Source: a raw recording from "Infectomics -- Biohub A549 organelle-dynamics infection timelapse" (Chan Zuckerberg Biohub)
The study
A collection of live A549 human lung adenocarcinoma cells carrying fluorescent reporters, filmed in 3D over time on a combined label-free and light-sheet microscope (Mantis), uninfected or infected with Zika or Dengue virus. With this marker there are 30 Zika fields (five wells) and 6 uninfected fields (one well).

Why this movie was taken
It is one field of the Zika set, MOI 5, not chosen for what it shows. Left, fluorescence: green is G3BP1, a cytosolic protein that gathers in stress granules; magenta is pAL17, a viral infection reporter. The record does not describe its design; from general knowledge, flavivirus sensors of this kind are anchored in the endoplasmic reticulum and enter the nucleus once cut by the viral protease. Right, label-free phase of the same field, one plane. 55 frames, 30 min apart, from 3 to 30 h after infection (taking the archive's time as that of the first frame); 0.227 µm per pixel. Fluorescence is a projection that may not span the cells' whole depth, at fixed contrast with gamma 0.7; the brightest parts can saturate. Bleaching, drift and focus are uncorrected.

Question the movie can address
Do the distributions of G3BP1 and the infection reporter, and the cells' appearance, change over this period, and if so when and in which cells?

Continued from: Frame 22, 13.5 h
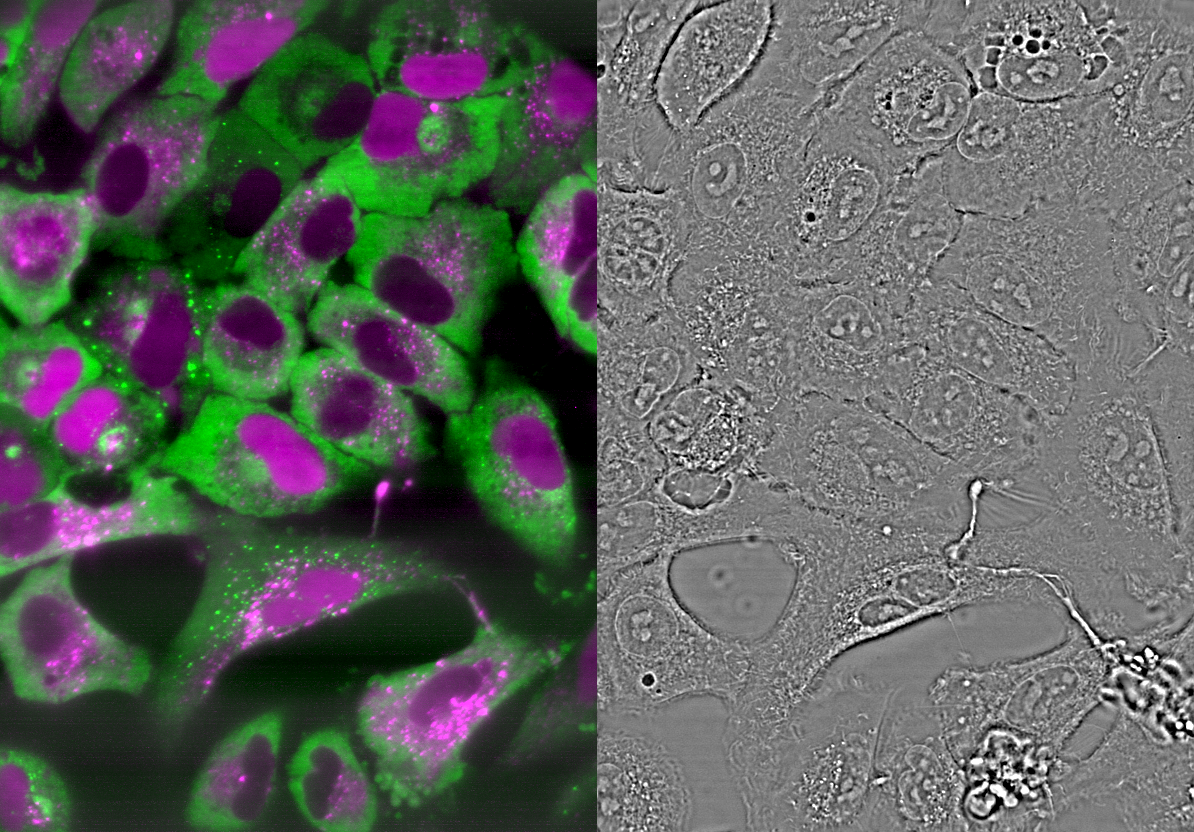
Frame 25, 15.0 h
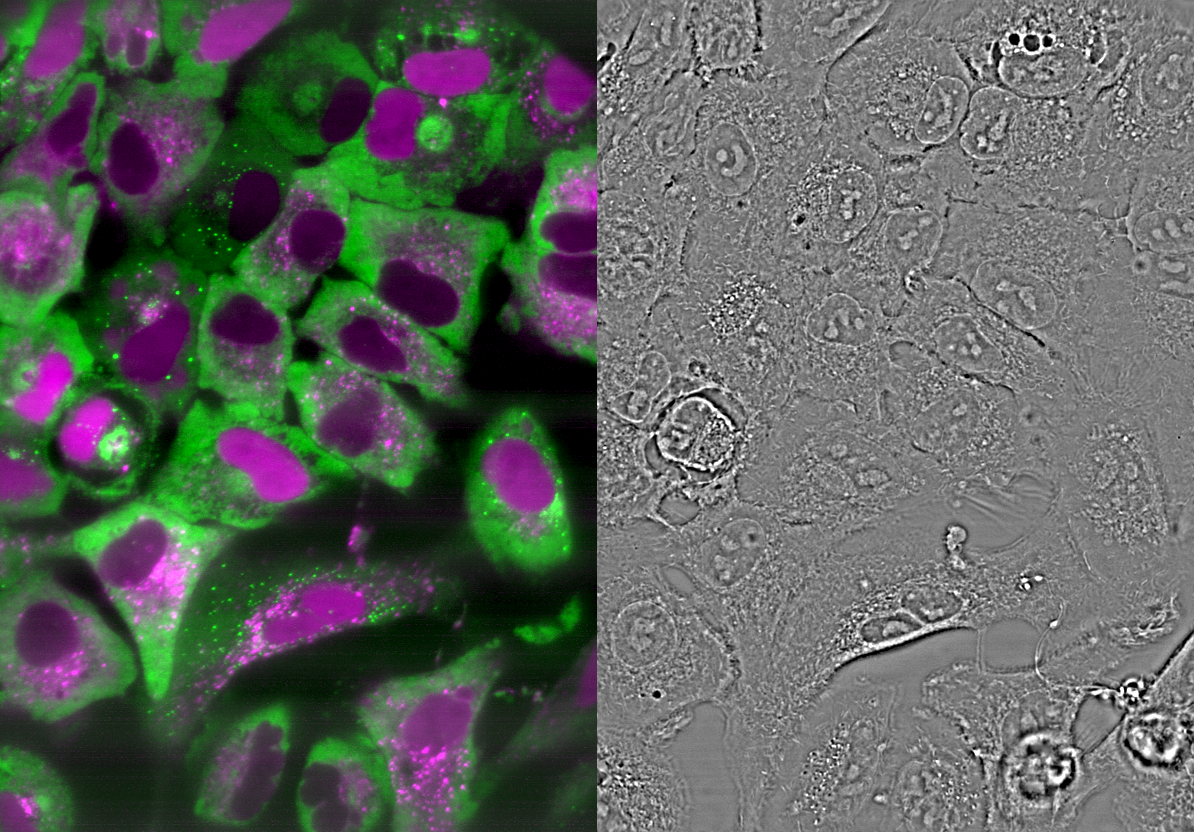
Stress and cell contraction now appear in cells with strongly pAL17-filled nuclei. The left-cluster cell with the mixed patch pulls away from its neighbours and is round and refractile by 14.5 h. Most visible G3BP1 is in a bright perinuclear patch and a thin peripheral rim. Its nucleus stays sharply bounded and full of pAL17, so this is not ordinary mitotic rounding; virus-induced damage or early death is plausible, though no lysis is visible. The ring-shaped patch in the upper-right indented cell also brightens, as expected if ER or replication membranes cluster there, possibly with G3BP1.

At the right of the central group, another pAL17-filled cell retracts as its small G3BP1 granules grow plainer through 14.0 and 14.5 h, roughly 4 h after its nucleus began to fill. Strong nuclear pAL17 and granules can therefore coincide. The candidate, by contrast, stays attached without clear granules. The binucleate and low-pAL17 cells keep theirs, while the dim left-cluster cell has fewer by 15.0 h, suggesting recovery.

An upper-left cell divides by 14.0 h, so proliferation continues alongside these responses.

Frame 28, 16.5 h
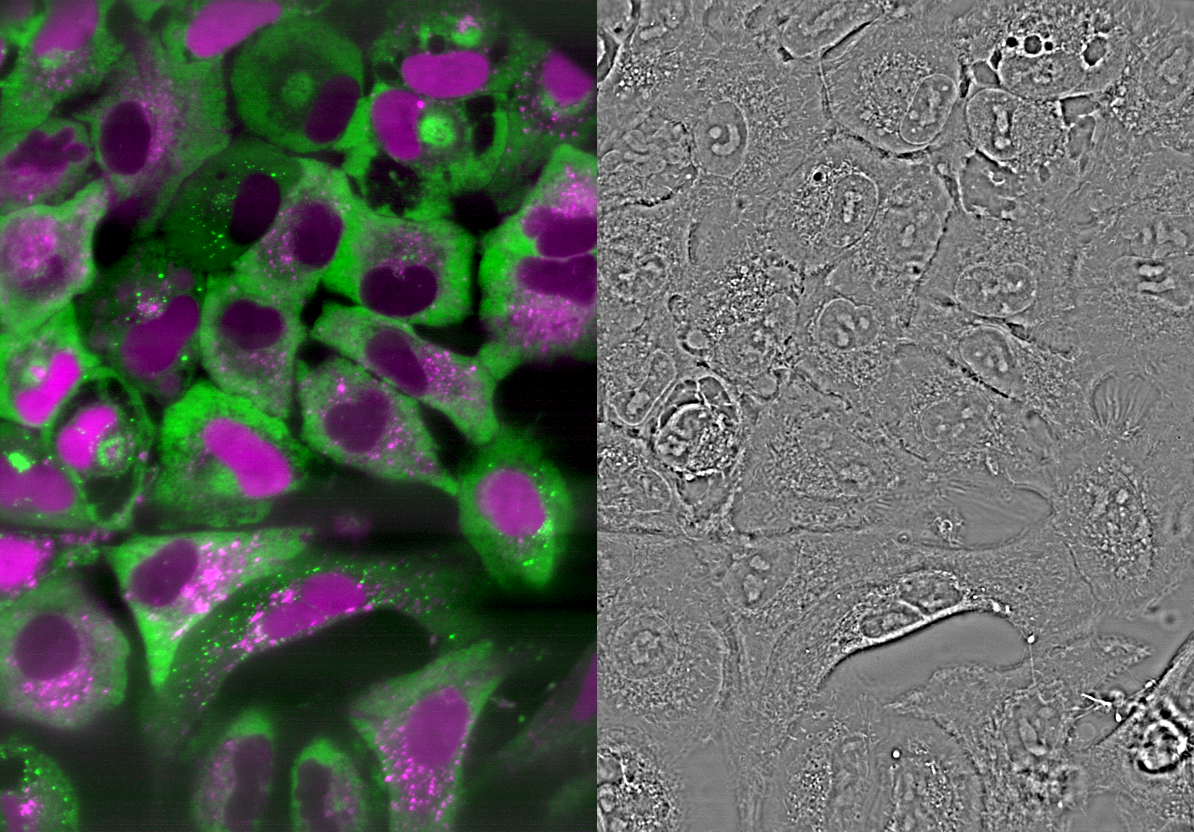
The most strongly affected cells are becoming vacuolated instead of simply shrinking. In the rounded left-cluster cell, a G3BP1-free space widens by 16.0 h, leaving a thin peripheral rim, while the mixed perinuclear patch dims and the nucleus stays full of pAL17. The upper-right cell with the indented nucleus opens similar clear spaces from 16.0 h, matched by voids in phase, around its persistent patch. In other work Zika drives paraptosis-like swelling of ER-derived vacuoles (reviewed in PMC9555206), which would fit, but retraction gaps or other swollen organelles remain possible. Neither cell visibly lyses.

Stress granules do not simply track this damage. They persist in the binucleate cell, the retracted pAL17-filled cell and the low-pAL17 upper cell, and return by 16.5 h in a bottom-left cell that had lost most of its own around 15 to 16 h.

The candidate stays attached without scattered granules, but by 16.5 h a compact G3BP1 patch has gathered in the hollow of its curved nucleus, as in the other two patch-bearing cells. The central cells keep pAL17-poor nuclei, though one nucleus becomes notched at 16.5 h; one frame cannot distinguish an early replication compartment from ordinary deformation.

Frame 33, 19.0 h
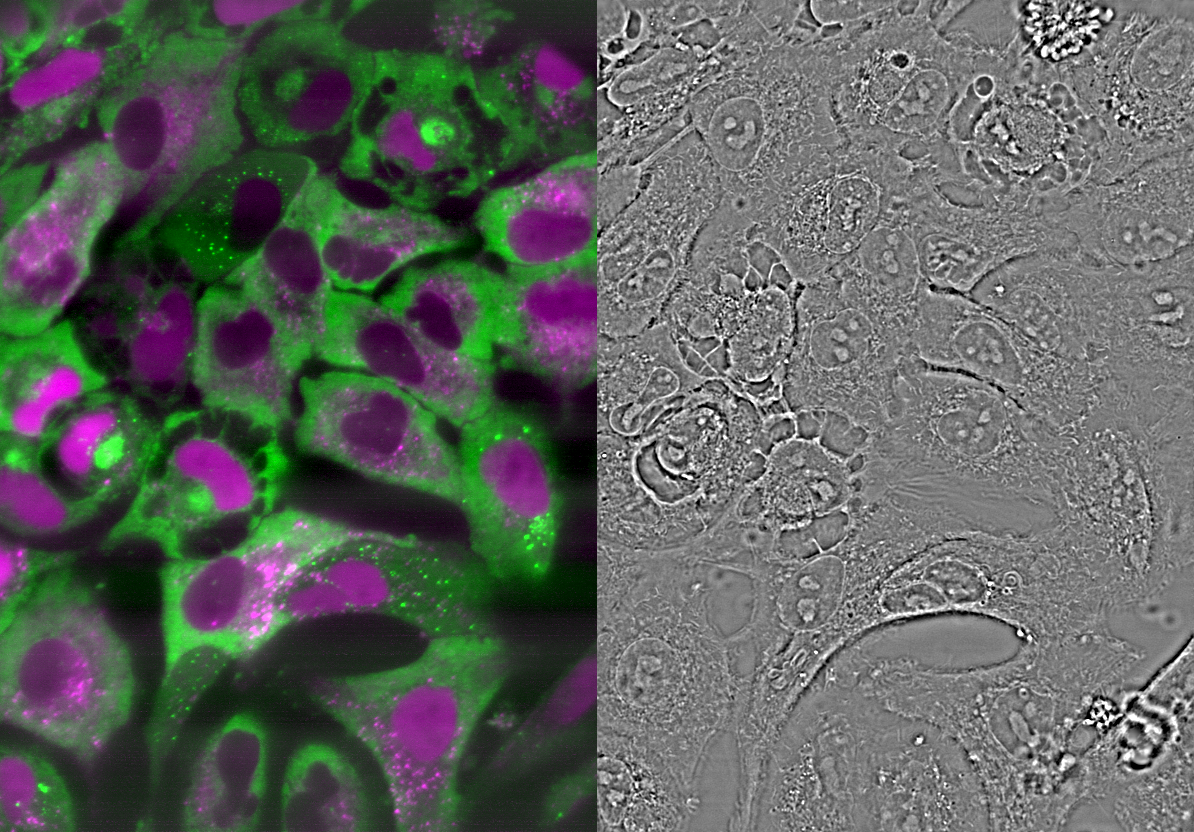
Vacuolation is now spreading between cells, and one strongly pAL17-positive cell dies. The candidate begins opening clear spaces at its margin by 17.5 h; by 19.0 h large vacuoles, split by thin cytoplasmic strands and matched in phase, ring it. Its nucleus stays sharply bounded and pAL17-filled, curved around a persistent G3BP1-containing patch, about 11 h after filling began. That sequence strengthens the case for infection with paraptosis-like ER swelling, though the vacuoles' origin remains unproven. The upper-right patch-bearing cell becomes similarly ringed, while its pAL17-filled, already vacuolated neighbour collapses between 18.0 and 18.5 h, losing nuclear pAL17 and most G3BP1, probably through membrane failure. The dim left-cluster cell, granular earlier, also vacuolates; its reporter is weak, but what there is now lies mainly in the nucleus.

The patch in the rounded left-cluster cell brightens again, so its earlier dimming was temporary. Granules persist in the binucleate and low-pAL17 cells without vacuolation.

A pAL17-poor central cell rounds at 17.5 h and has divided by 18.0 h; its indented nucleus at 16.5 h probably reflected ordinary deformation or approaching mitosis. This is the cell that carried granules at 3 h. It cleared them, formed no more and kept a dark nucleus throughout, so that early stress probably had little to do with viral replication.

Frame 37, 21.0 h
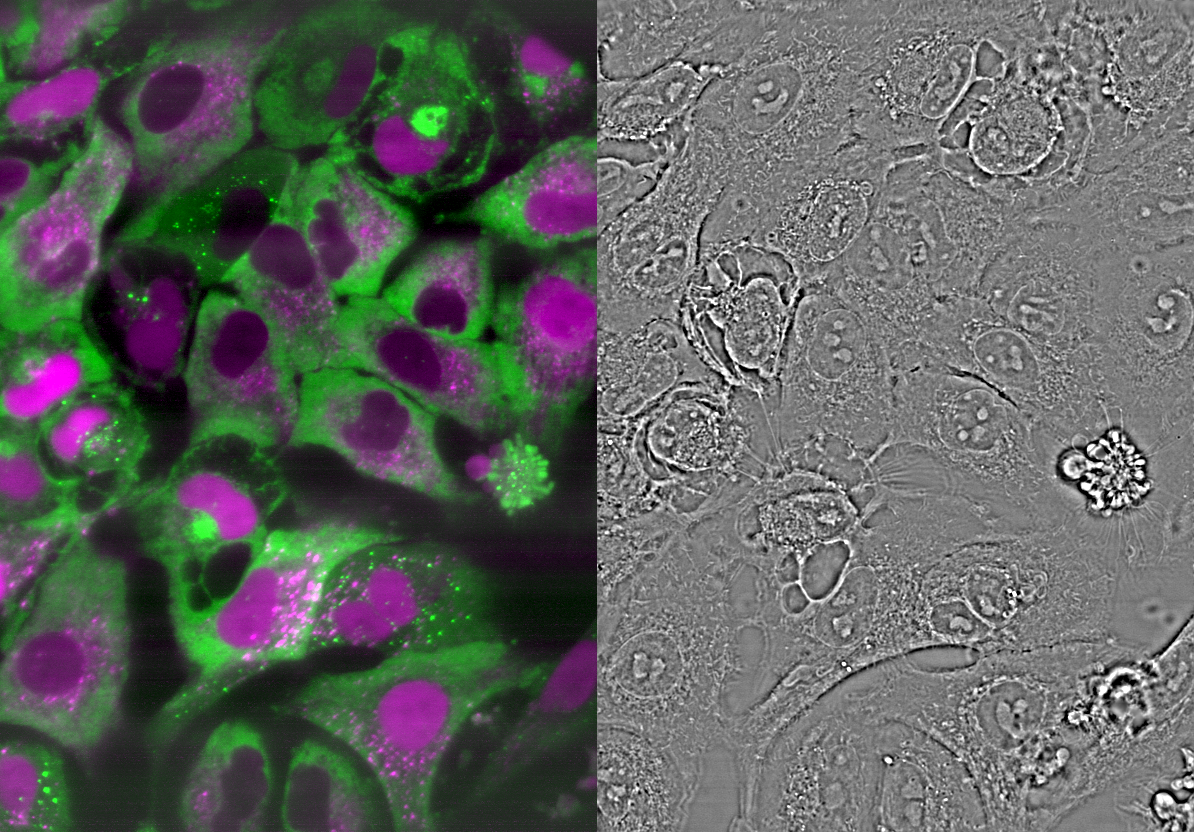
Apoptosis-like death now takes a cell that had both strong nuclear pAL17 and stress granules. The retracted cell right of the central group keeps its granules and shape through 20.0 h, then blebs all over by 20.5 h. By 21.0 h it is a compact, blebbed mass, with pAL17 in a small rounded body at its edge, probably a condensed or fragmented nucleus. Slow stress thus gives way to execution within an hour, although granules need not have caused it: the binucleate and low-pAL17 cells remain attached with theirs.

The candidate follows another course. Its vacuoles enlarge as dividing strands disappear, suggesting fusion, while its perinuclear G3BP1 patch becomes brighter and tighter and its nucleus stays filled. In the rounded left-cluster cell, the patch instead dims at 19.5 h and breaks up from 20.0 h into scattered puncta, so these assemblies are not permanent. The dim vacuolated cell gains a few bright granules.

Nuclear pAL17 rises in the binucleate cell's left neighbour, nearly doubling between 19.0 and 21.0 h, and climbs in a right-edge cell too, both without division, possibly newly detectable cleavage. Central cells change little.

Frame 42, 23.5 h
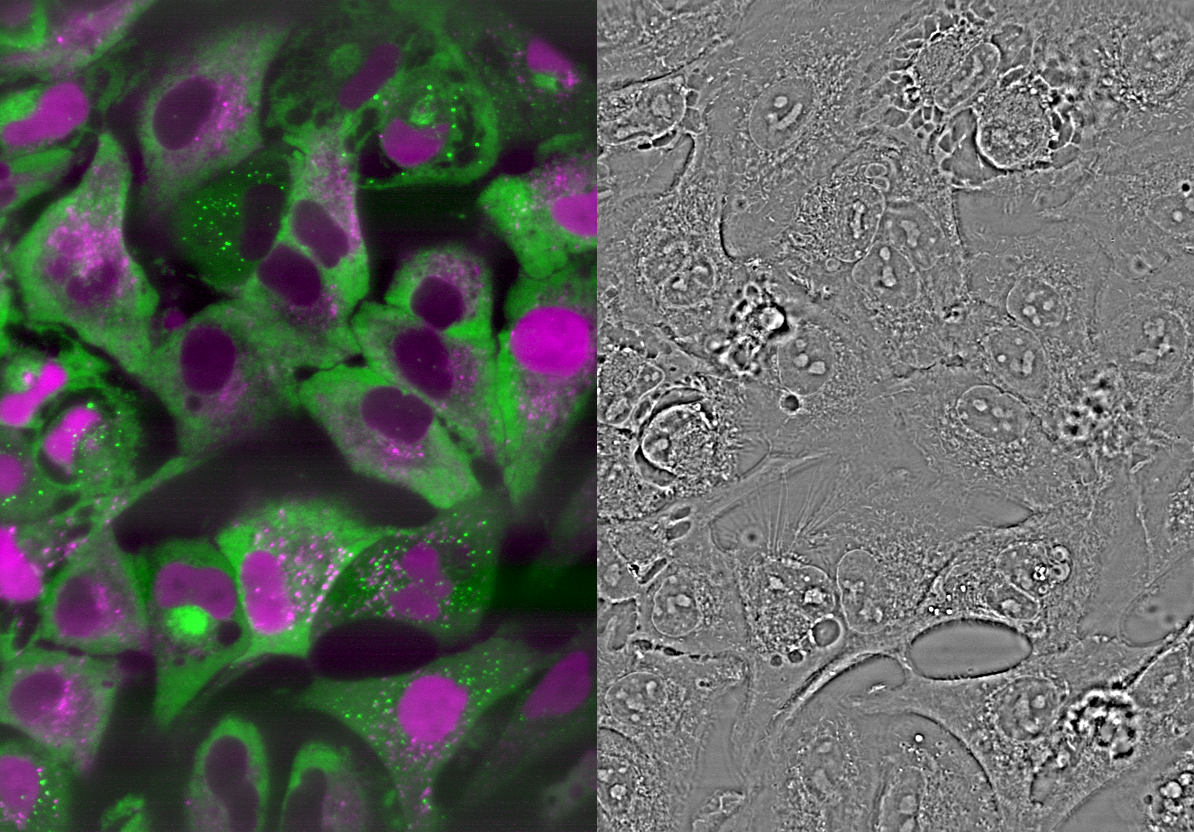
Vacuolation now has different outcomes. The dim left-cluster cell stays swollen until 22.0 h, then collapses into blebs by 22.5 h and fragments. The candidate instead loses most of its large vacuoles by 23.5 h as it draws in and cytoplasm refills the space; emptying, membrane retrieval or closure of retraction gaps could explain this, and it need not mean recovery. Its G3BP1 patch grows brighter while nuclear pAL17 dims from about 22.5 h, perhaps through leakage, lower reporter supply or nuclear flattening.

In the upper-right vacuolated cell, the G3BP1 patch fades from 21.5 h to a faint remnant and scattered granules become prominent, much as in the rounded left-cluster cell. Its left neighbour becomes foamy from 22.5 h.

The bottom pAL17-filled cell forms granules around 22.0 to 22.5 h; they become finer by 23.5 h but persist, so translation there is probably still restrained. The right-edge cell's nuclear pAL17 goes on rising, possibly from increasing cleavage. A lower-left cell divides by 22.5 h, and the apoptotic body near the central group loses its G3BP1, probably as its membrane fails.

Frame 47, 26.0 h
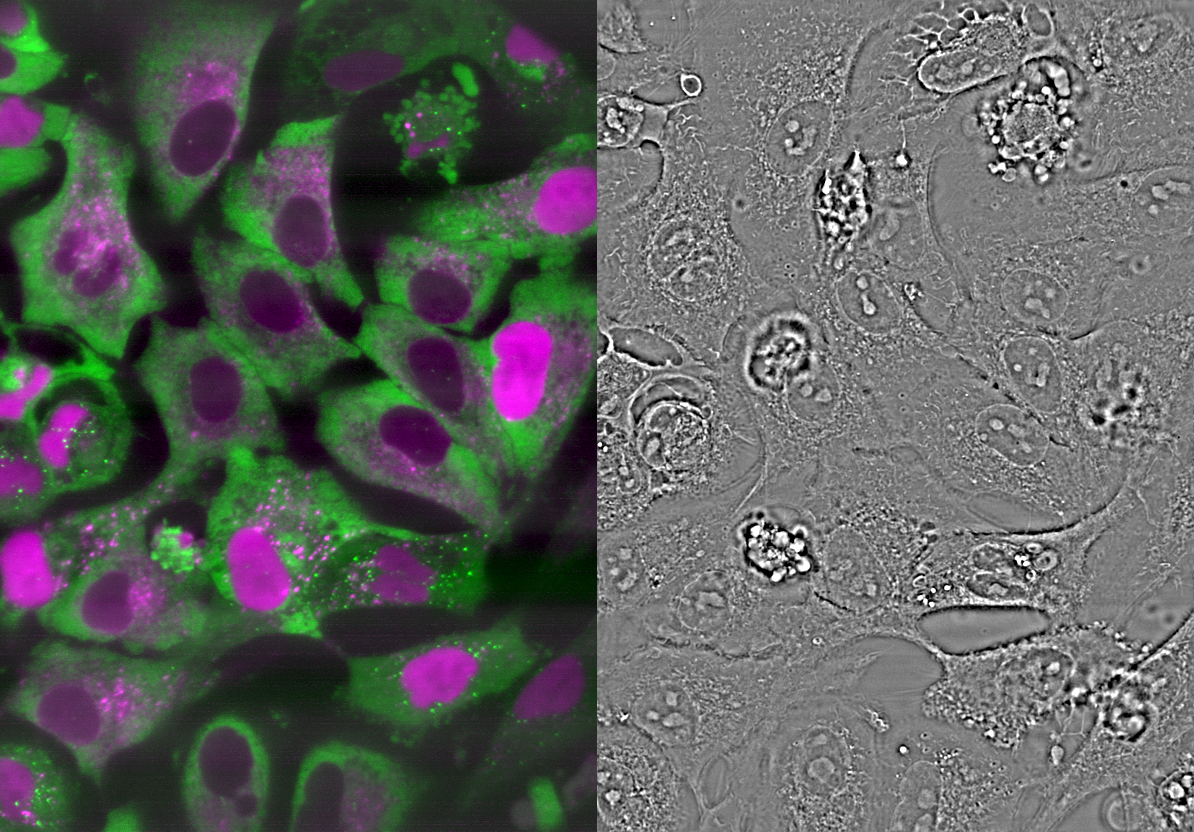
Apoptosis-like death now takes cells from both response patterns. The candidate keeps its bright G3BP1 patch through 24.5 h. By 25.0 h the patch has dispersed, G3BP1 spreads through a contracting cell body and the nucleus is distorted. By 25.5 h only a blebbed mass remains, later holding a small pAL17 body, probably condensed nucleus. Its loss of vacuoles thus came shortly before collapse, some 19 h after its nucleus began to fill. The upper-right vacuolated cell blebs by 25.5 h, about 4 h after its own patch faded, and its filled nucleus disappears. Patch breakdown therefore precedes or accompanies death in both, though the rounded left-cluster cell survives without its patch.

The low-pAL17 cell also blebs by 24.0 h and then loses its G3BP1, after many hours with granules. Prolonged stress may have contributed, but its weak reporter cannot reveal infection.

Nuclear pAL17 strengthens in the binucleate cell's left neighbour and the right-edge cell, consistent with continuing cleavage. The central cells' nuclei stay pAL17-poor, and the binucleate cell survives with granules.

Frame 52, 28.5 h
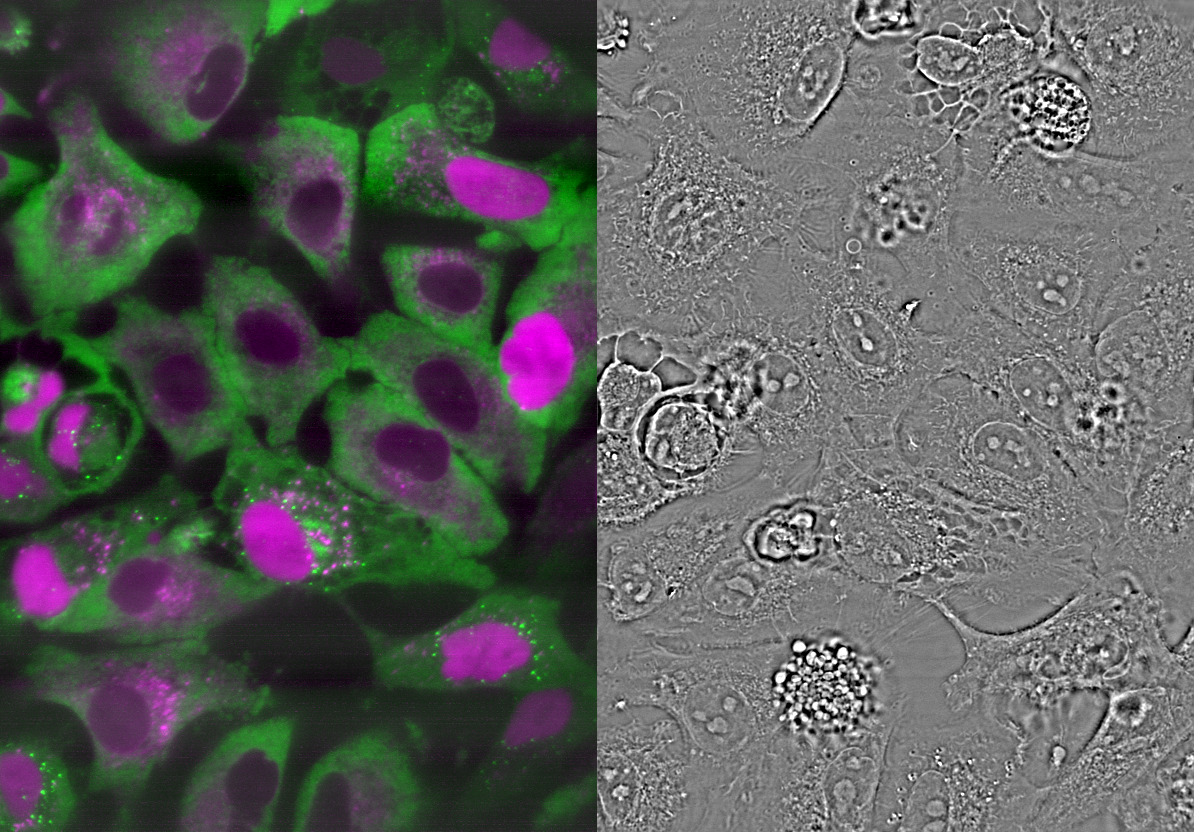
The binucleate cell's long stress ends in its loss: it keeps its G3BP1 granules through 27.5 h, then is gone by 28.0 h, leaving bare space. It probably died and detached. A blebbed body appears in phase lower down at that time and could be its remains, but the frames do not link them; no fluorescence can be assigned to it, perhaps because it floats above the imaged depth. The cell's earlier survival was therefore only a delay.

Its strongly pAL17-filled left neighbour now enters the candidate's course. It opens clear spaces beside the nucleus by 27.5 h, its margin becomes foamy, and by 28.5 h G3BP1 gathers in a perinuclear patch among pAL17 puncta, over 8 h after nuclear pAL17 began rising. This repetition fits cleavage preceding viral membrane remodelling. The left-cluster cell with a compact G3BP1 patch has clear spaces along its margin that grow into large vacuoles from 26.5 h, and the right-edge cell's filled nucleus becomes indented, without a clear patch.

The candidate's remains lose pAL17 and then G3BP1, as expected for leaking membranes. Central cells remain pAL17-poor and intact, so they are either uninfected, delayed or controlling infection.

